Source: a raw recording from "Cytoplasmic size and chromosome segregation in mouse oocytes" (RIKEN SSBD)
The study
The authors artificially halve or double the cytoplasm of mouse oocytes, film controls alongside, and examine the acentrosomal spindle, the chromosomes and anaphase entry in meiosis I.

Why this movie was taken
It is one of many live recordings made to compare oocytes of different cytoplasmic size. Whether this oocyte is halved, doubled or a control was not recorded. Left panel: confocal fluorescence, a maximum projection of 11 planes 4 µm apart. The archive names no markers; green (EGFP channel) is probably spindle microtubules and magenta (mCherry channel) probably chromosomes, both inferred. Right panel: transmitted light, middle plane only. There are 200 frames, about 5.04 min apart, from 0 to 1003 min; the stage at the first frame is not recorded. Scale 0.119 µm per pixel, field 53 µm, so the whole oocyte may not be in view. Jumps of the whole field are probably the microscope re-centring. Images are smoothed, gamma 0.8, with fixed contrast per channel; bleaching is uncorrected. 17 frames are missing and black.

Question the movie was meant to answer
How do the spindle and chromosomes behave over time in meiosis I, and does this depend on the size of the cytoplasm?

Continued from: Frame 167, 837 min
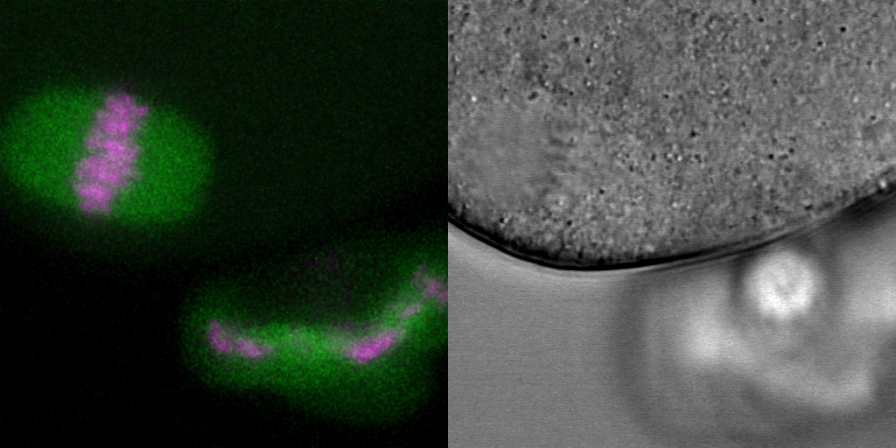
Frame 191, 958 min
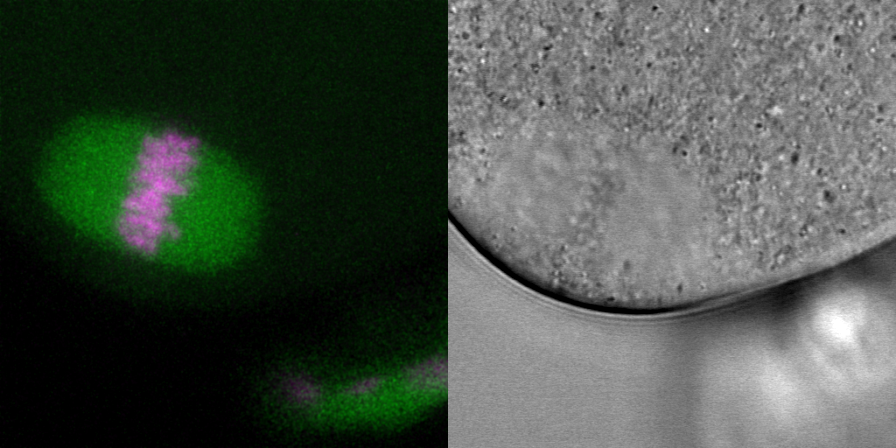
The oocyte keeps its meiosis II chromosomes at the spindle equator for another two hours, which makes a true metaphase II arrest much more likely than the earlier short views could. Its plate stays about 14–15 µm long and 6 µm wide with ragged edges, and no sister sets separate, roughly 2.6 h after it was first seen aligned. Emi2 probably keeps APC/C inhibited, so cyclin B and securin persist until a fertilisation signal arrives. The barrel-shaped spindle, now whole in view at about 27 µm long, keeps its broad ends and still lies near the cortex behind a thin granular layer.

Both spindle halves are again granule-free in transmitted light by 937–958 min, confirming that the half "lost" at 837 min had only left focus.

The polar body never forms a plate: its chromosome groups remain strung along the curved microtubule band to 937 min. At 877 min the neck-side cluster brightens as the 10 µm round body sharpens, but overlaps only part of it, so whether that body contains the chromatin stays uncertain. The fading at 958 min is probably lost depth.

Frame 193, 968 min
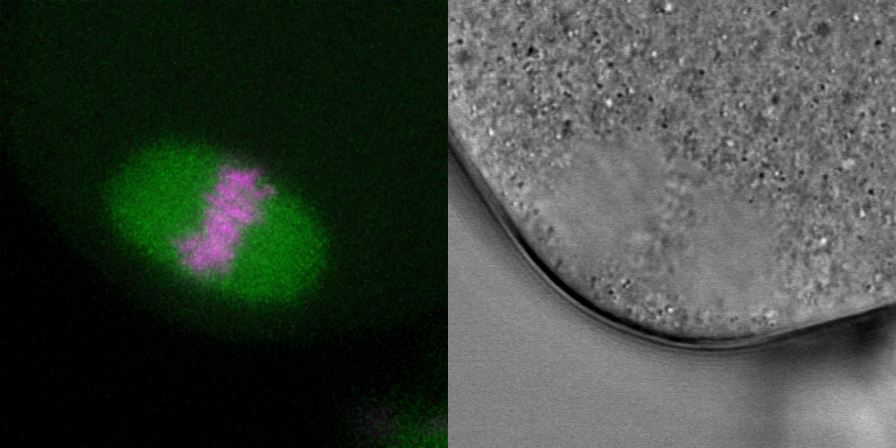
The oocyte stays in what is probably metaphase II arrest, its chromosomes still held as one set at the spindle equator about 2.8 h after the plate was first seen. The plate keeps its length of about 14 µm. By 968 min a few chromosomes at its cortex-side end jut toward one pole and others at the opposite end jut toward the other, giving it a slightly skewed outline. Small oscillations as sister kinetochores are pulled both ways could cause this, as could a slight turn in depth. No two sets move apart, so it is not the start of anaphase.

The spindle remains barrel-shaped and about 27–28 µm long. It shifts together with the nearby cortex and turns only about 5°, so the whole oocyte, or the field, has moved. Both halves stay granule-free, with the chromosome strip clearer between them, so dense microtubules probably still exclude organelles. The polar body has almost left the view, so its chromosomes cannot be followed.

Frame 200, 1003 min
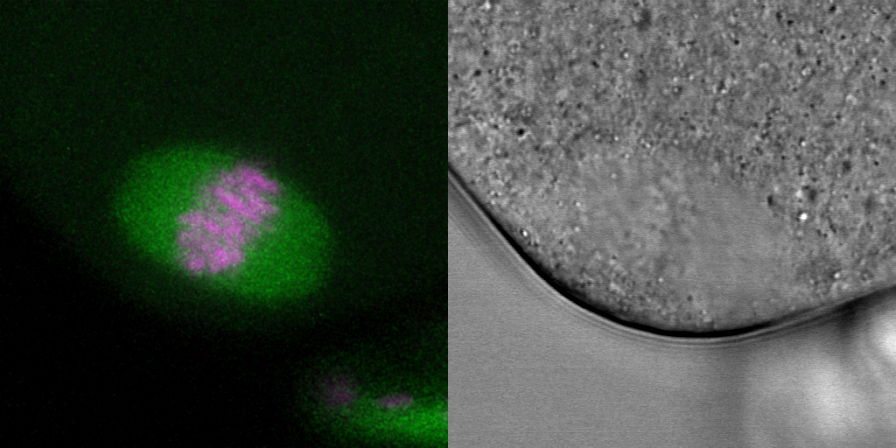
The oocyte ends the movie with its chromosomes still one set at the spindle equator, about 3.4 h after the plate was first seen, so metaphase II arrest remains the best reading. The plate is compact to 978 min, about 5.5 µm wide at half height, then broadens gradually from 983 min to about 7 µm at 1003 min and resolves into separate bodies.

Tilt probably explains most of this: the spindle looks about 1 µm shorter, the half farther from the polar body turns more granular in transmitted light by 1003 min as it leaves focus, and the polar body shifts back into view a few micrometres closer. Real loosening of the plate may contribute. Early sister separation cannot be wholly excluded, but no gap opens, whereas anaphase I carried its sets nearly 18 µm apart within 5 min of the first signs of parting.

The polar body still shows two separate chromosome groups and no plate. One cell, probably doubled, cannot show how cytoplasmic size affects division without the other recordings.

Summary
A mouse oocyte builds a centrosome-free spindle, segregates homologues into a small polar body, then holds sister chromatids for fertilisation. This cell began with two germinal vesicles, so it is probably a fused, doubled oocyte. Both nuclei broke down between 30 and 40 min, and their chromosomes joined one microtubule mass. The mass rounded into a ball by about 161 min, then gained an axis, and a plate formed by about 338 min. The spindle turned in view between 358 and 433 min. Homologues probably began parting near 499 min; two sets lay about 18 µm apart by 504 min, as the spindle swung across the cortex and the polar body bulged out, and 28 µm apart by 514 min. The polar body's neck narrowed to about 3 µm or less by 585 min; abscission was not shown. The oocyte's chromosomes stayed condensed, entered a new spindle by 615–625 min, and were aligned when seen again at about 801 min. They remained one set to 1003 min, probably in metaphase II arrest. Cdk1, APC/C, separase and Emi2 explain this sequence from other work; none was imaged.

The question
Partly. The movie shows the order of meiosis I clearly: two intact nuclei (to 30 min), a pooled spindle (106), a ball without poles (192), a plate (338–433), anaphase (499–529) and polar body formation (504–585). The spindle gained an axis about 3 h after breakdown, within the 3.4 ± 1.3 h reported for stable bipolar spindles in control mouse oocytes [PMC7253481], so spindle building was not clearly slow. The plate took about 5 h, against roughly 3–4 h in two companion recordings that began with one nucleus, but that is too few to call a delay. Anaphase came about 7.7 h after breakdown; three one-nucleus companions divided after about 6 h, after some 14 h or more, or not within 13 h, so timing does not single this cell out. No laggards were visible, although the plate looked loose at 474 min. Two chromosome sets are also present and could mimic any effect of a large cytoplasm. No recording's size class is known and this cell's volume was never in view, so the movie cannot show whether cytoplasmic size matters.

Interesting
1. The polar body kept its chromosomes condensed and assembled microtubules (605–791 min), but never held a stable plate. In a one-nucleus companion oocyte the polar body did the same and then pinched into two lobes, so the behaviour does not need two chromosome sets. It may inherit enough Cdk1 activity to build a spindle but not to organise poles or attachments. Confidence is high for the behaviour, low for the cause. Test: image pole and kinetochore markers and a Cdk1 sensor in polar bodies of different sizes.

2. At 474 min some chromosomes lay off the plate, one clearly, about 25 min before anaphase. Tilt is the likelier explanation, and the plate of a one-nucleus companion also spread, from about 8 to 12 µm, in its last 25 min before anaphase, so a large cytoplasm is not required. If some chromosomes were truly misaligned, the checkpoint could still have been satisfied, since in mouse meiosis I it responds only weakly to a few of them [PMC3898714]. Confidence is low. Test: track kinetochores in 3D with Mad2 and securin reporters, in normal, halved and doubled oocytes.

3. The oocyte's half of the anaphase spindle faded before the polar body's, whose cone persisted at 605 min. The same order appears in a one-nucleus companion. Local cytoplasm may set disassembly timing, for example through earlier Cdk1 return in the oocyte. Confidence is moderate for the asymmetry, though depth could contribute, and low for the cause. Test: volumetric tubulin photoactivation with a Cdk1 sensor.

